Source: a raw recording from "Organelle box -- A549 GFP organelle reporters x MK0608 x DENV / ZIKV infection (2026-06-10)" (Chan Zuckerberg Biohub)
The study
Live human lung adenocarcinoma A549 cells, each well carrying one GFP organelle marker and one mCherry virus reporter, are imaged with no infection or with dengue or Zika virus, and with the replication inhibitor MK-0608 or its solvent DMSO.

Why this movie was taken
It is one of 16 fields of the Zika virus plus DMSO (vehicle) condition with this marker; the set also has uninfected and MK-0608 (30 µM) wells. Top left: GFP-TOMM20 (mitochondrial outer membrane), a maximum projection that may not span the cells' whole depth. Top right: label-free phase, one plane. Bottom left: mCherry pAL17, a Zika translocation sensor; from general knowledge, such sensors are anchored in the endoplasmic reticulum and move into the nucleus if cut by the viral protease. Bottom right: merge, GFP green, mCherry magenta. Spinning-disk confocal, 0.352 µm per pixel, gamma 0.7, fixed contrast; the brightest parts can saturate. Four frames, at 0, 6, 12 and 18 h after the first; filming began a few hours after virus was added, dose not given. Cells can move, divide or detach unseen between frames; bleaching, drift and focus are uncorrected.

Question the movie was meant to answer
Do the mitochondria, the sensor's location and the cells' appearance change over 18 h in the virus-treated well without antiviral, and if so how and when?

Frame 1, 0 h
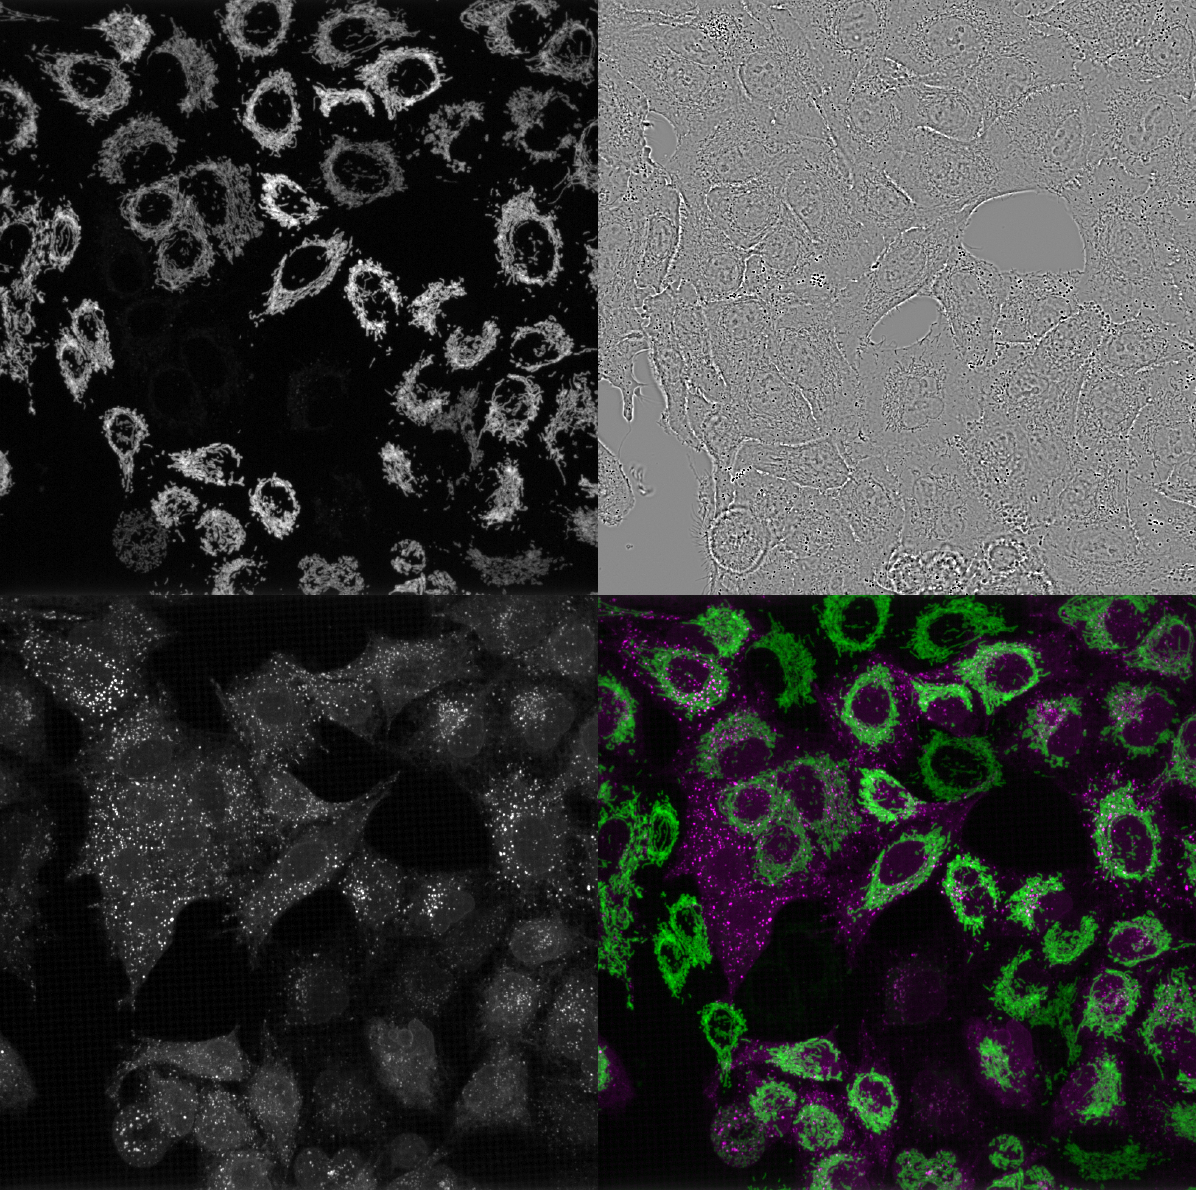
These A549 lung epithelial cells form a nearly continuous sheet with a few bare gaps, and they offer Zika virus the ER membranes on which it is known to replicate. There the viral protease NS2B3 cuts the viral polyprotein. The pAL17 sensor, presumably tethered to the ER, should release mCherry into the nucleus when that protease cuts it. TOMM20 reports whether the mitochondria, which contact the ER and host antiviral MAVS signalling, keep their shape. With only DMSO present, nothing should block replication.

A few hours after virus addition, most cells look healthy: they are spread and flat, and their mitochondria form threads and short rods packed around dark nuclei, or to one side of them. TOMM20 brightness differs widely and some cells are almost unlabelled, probably from uneven expression. The sensor is spread through the cell body with many bright puncta, some clustered beside the nucleus, perhaps lysosomes or aggregates. Some nuclei carry a modest haze, but none clearly outshines its cytoplasm, so widespread cleavage is not evident. That fits early infection, though uninfected cells could look the same.

A few cells near the lower edge are rounded, with mitochondria scattered throughout; they may be dividing, but rounding from stress is possible.

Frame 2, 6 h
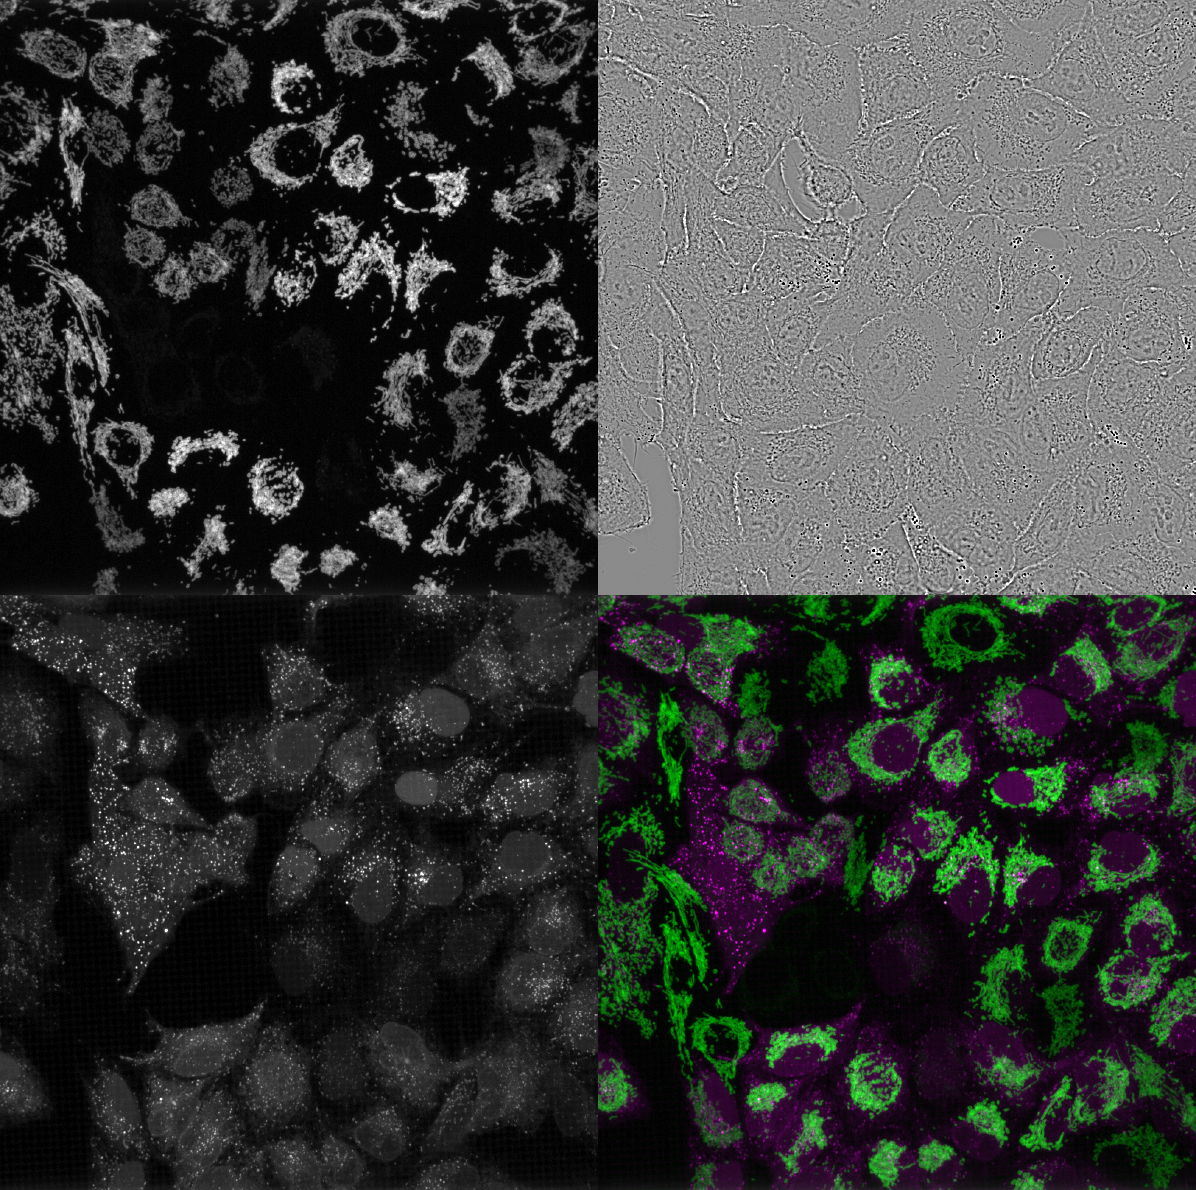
Viral protease is now probably active in a subset of cells. Mainly in the upper-right part of the sheet, several nuclei have become smooth, filled ovals of pAL17 signal brighter than the surrounding cytoplasm, as expected if NS2B3 cuts the sensor off the ER and mCherry enters the nucleus. Most are only about twice as bright as their surroundings, so release is probably recent or partial. Elsewhere, including the large puncta-rich territory on the left, no such enrichment appears, so infection is probably uneven or out of step. The puncta persist beside some filled nuclei, so they may be a pool the protease does not reach.

The mitochondria have not clearly responded yet. In several cells with filled nuclei they are heaped on one side of the nucleus, and some look shorter than at 0 h, but uninfected fields show as many heaps and a similar small shortening over these hours. Crowding or normal cell shape explains this as well as remodelled ER does.

The sheet remains viable: bare area has fallen from roughly 5% to below 2% as cells spread, although one new gap has opened beside a rounded cell in the upper left. The rounded cells at the lower edge are gone, with two compact neighbours there that may be daughters.

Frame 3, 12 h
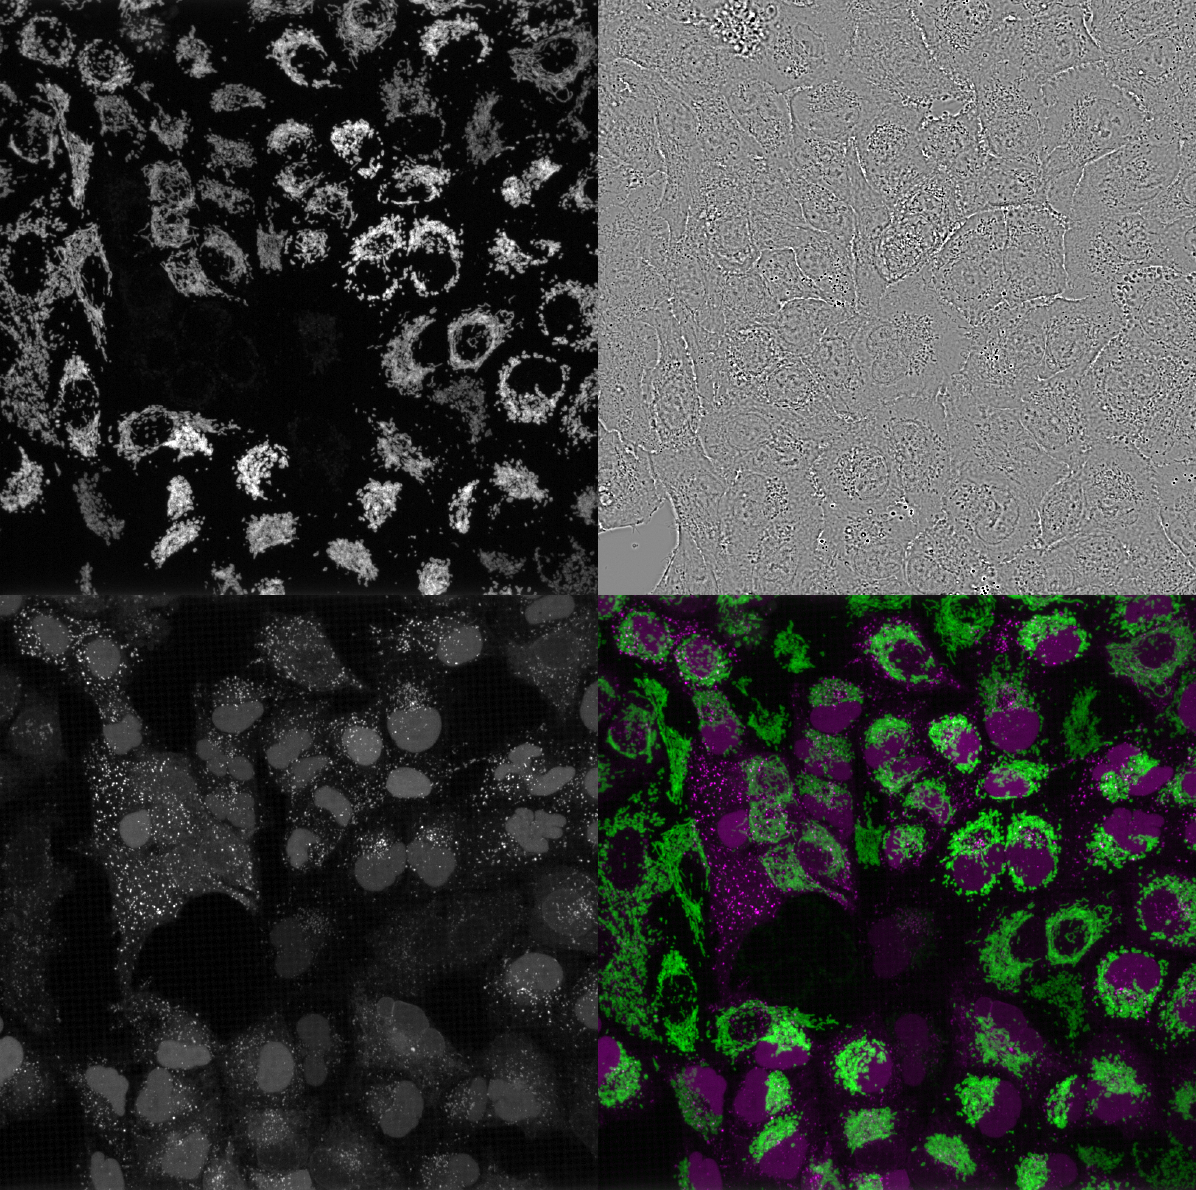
Protease activity has probably spread through most of the sensor-expressing cells. pAL17 now fills nuclei across the upper left and the lower sheet as well as the earlier upper-right group, about 30 in all, typically near three times as bright as their surroundings. Uninfected fields show no such wave at this time, and virus-treated fields with MK-0608 show only a few weak examples, so this step follows viral replication. Even the puncta-rich territory on the left now contains a filled nucleus, so infection there was probably delayed rather than absent. Puncta persist beside filled nuclei, which again suggests a pool that cleavage does not release.

Many cells with filled nuclei now have shorter, grainier mitochondria, some ringing the nucleus in beads. This shortening since 6 h is modest but absent from uninfected fields, and Zika-induced fission is reported in neural cells (PMC7785723). Heaping against one side of the nucleus, common in the lower sheet, is equally common without virus. Some filled nuclei are indented or lobed. Flaviviruses gather ER into perinuclear replication compartments (PMC10754076); that these press on the nucleus is a guess. Sensor-poor spindle cells on the left keep longer threads, but pAL17 cannot report their infection status.

The sheet stays attached and has narrowed the lower-left gap, so there is no widespread death. One rounded, granular cell at the top is probably dying: its TOMM20 is hazy, whereas the rounded cells at 0 h kept crisp mitochondria.

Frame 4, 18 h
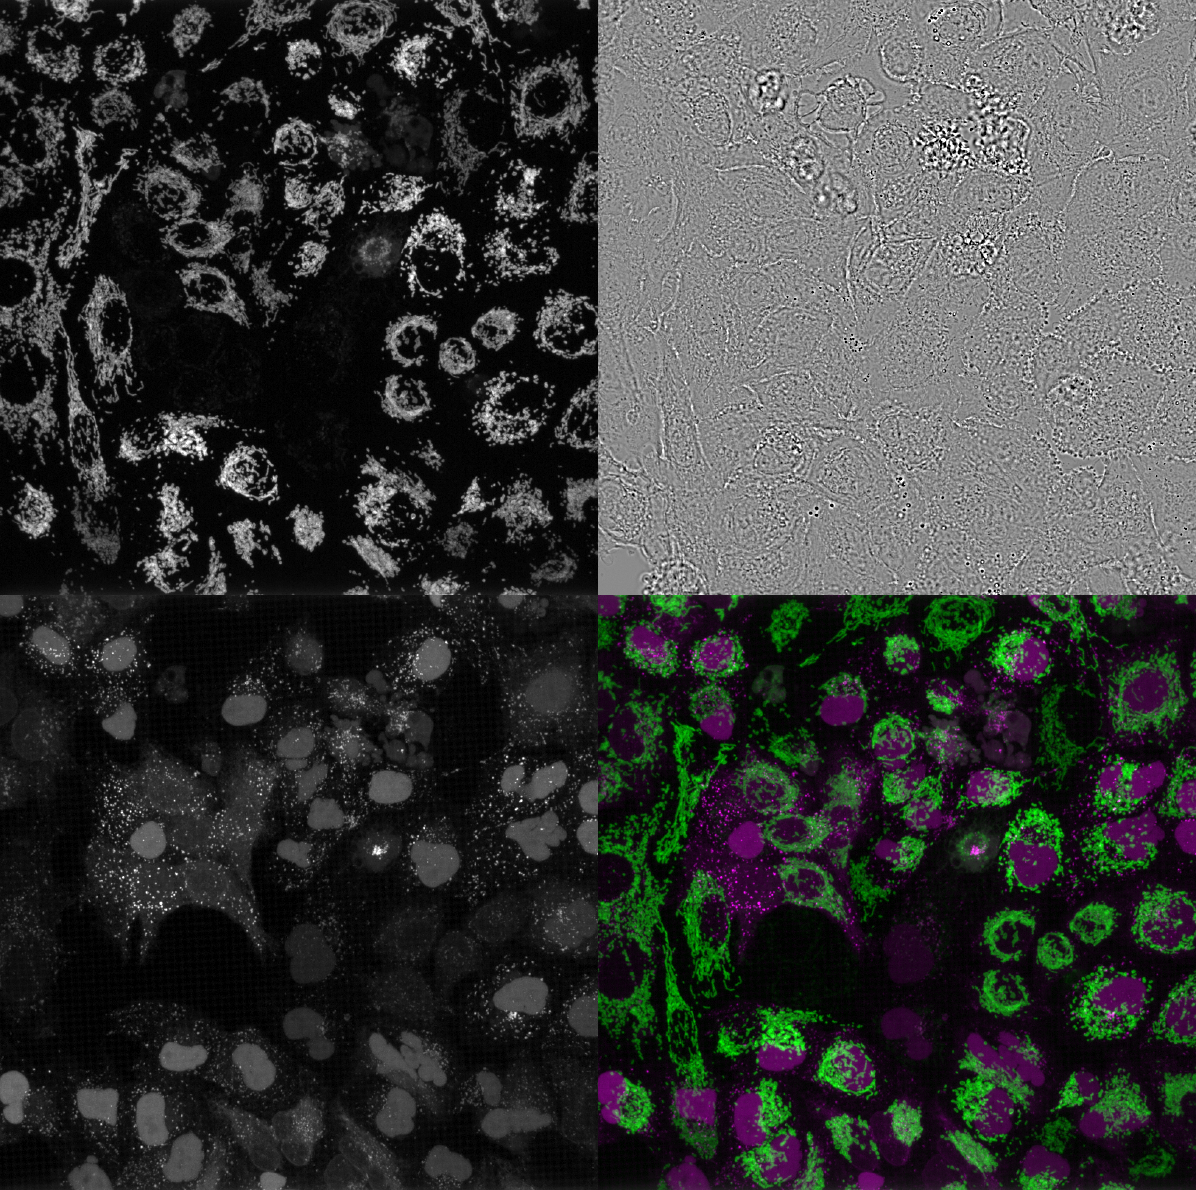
Some cells are now dying within a sheet that otherwise remains attached. In the upper middle, several have become rounded, granular or blebbed in phase, and another granular body lies at the top right. Where two of the upper-middle cells lie together, lobed bodies carry diffuse pAL17 and faint, structureless TOMM20, so mitochondrial organisation is lost; two cells with filled nuclei occupied that site at 12 h. One of the paired cells with beaded mitochondria and filled nuclei at 12 h has probably collapsed too: in its place are hazy TOMM20, a tight knot of puncta and no filled nucleus, while its neighbour persists. Death after protease activity fits Zika cytopathic effect, probably apoptosis. Uninfected and MK-0608 fields show no comparable cluster at this time, which argues against imaging stress or crowding alone. In another study, A549 cells began to round about 24 h after Zika infection (PMC9431523).

Most filled nuclei persist, some deeply lobed, and the nuclear signal stands out further as the cytoplasm dims, so sensor release precedes death and many cells survive it for hours. The puncta-rich territory still has only one clearly filled nucleus, so cleavage remains uneven.

Mitochondria do not fragment uniformly: some cells keep beads, others keep threads around filled nuclei. On the right, four small, sensor-poor cells replace two larger ones, probably through division, so proliferation apparently continues alongside death. Beside them, a weakly labelled cell has shrunk to a small structureless remnant of TOMM20, perhaps another death.

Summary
Zika virus replicates on ER membranes, where its NS2B3 protease cuts the viral polyprotein. pAL17, presumably ER-tethered, should release mCherry into the nucleus when cut. TOMM20 outlines the mitochondria. At 0 h, the A549 sheet was spread and largely healthy. The sensor lay in cytoplasm and puncta, no nucleus clearly outshone its cytoplasm, and mitochondria formed threads and short rods. By 6 h, several nuclei, mainly in the upper right, had filled with mCherry, suggesting protease activity in a subset of cells. By 12 h, filled nuclei were widespread among sensor-expressing cells, about 30 in the field. Many of these cells had short, grainy mitochondria, some beaded around the nucleus, some nuclei were indented or lobed, and one cell at the top was probably dying. By 18 h, most filled nuclei persisted, while a cluster of upper-middle cells had rounded or blebbed and lost mitochondrial structure, some where filled nuclei had been at 12 h. The sheet otherwise stayed attached, and some sensor-poor cells had probably divided. Sensor release therefore generally came first, with visible death following hours later.

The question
Largely yes. The sensor's location changes clearly: absent nuclear enrichment at 0 h, a subset at 6 h, most sensor-expressing cells at 12 h, maintained and stronger at 18 h. Onset in any cell is known only to within 6 h. Two uninfected DMSO fields show no such wave, and two virus-treated MK-0608 fields show it later and weaker, with roughly half to two-thirds as many filled nuclei at 18 h, so release depends on infection and the inhibitor appears to delay rather than abolish it. Cell appearance changes later: one probably dying cell at 12 h and a cluster at 18 h, not matched in those controls. Mitochondria change least: modest shortening between 6 and 12 h beyond that in uninfected fields, and collapse in dying cells, yet some cells with filled nuclei keep threads. Heaping beside the nucleus is equally common without virus. A few fields from one well per condition cannot exclude well-to-well differences.

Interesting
1. Several filled nuclei are indented or lobed at 12 and 18 h, most strikingly on the right and in the lower sheet. In one lower-sheet cell the nuclear rim was already lobed at 12 h while its sensor was still largely cytoplasmic, and the nucleus filled only by 18 h, so lobing need not follow sensor release. Perinuclear replication membranes may deform nuclei, or failed mitosis may have produced these shapes. The shapes are clear, but the cause is a guess. Lamin and dsRNA staining with frequent DNA imaging, in infected and control wells, could separate these.

2. The puncta-rich left territory contains several mitochondria-ringed nuclei but only one clearly filled nucleus at 12 and 18 h. If it were one shared cytoplasm, freed mCherry should reach every nucleus, so these are probably separate, overlapping cells infected unevenly. Confidence is moderate; a membrane dye with NS3 or E staining would test it.

3. Bright pAL17 puncta persist beside filled nuclei. Uninfected cells carry similar puncta, so infection does not create them; they may be lysosomal or aggregated mCherry that cleavage cannot release. Persistence is clear, identity unknown. LAMP1 and ER co-labelling, plus a cleavage-resistant sensor, would show whether this pool limits the readout.

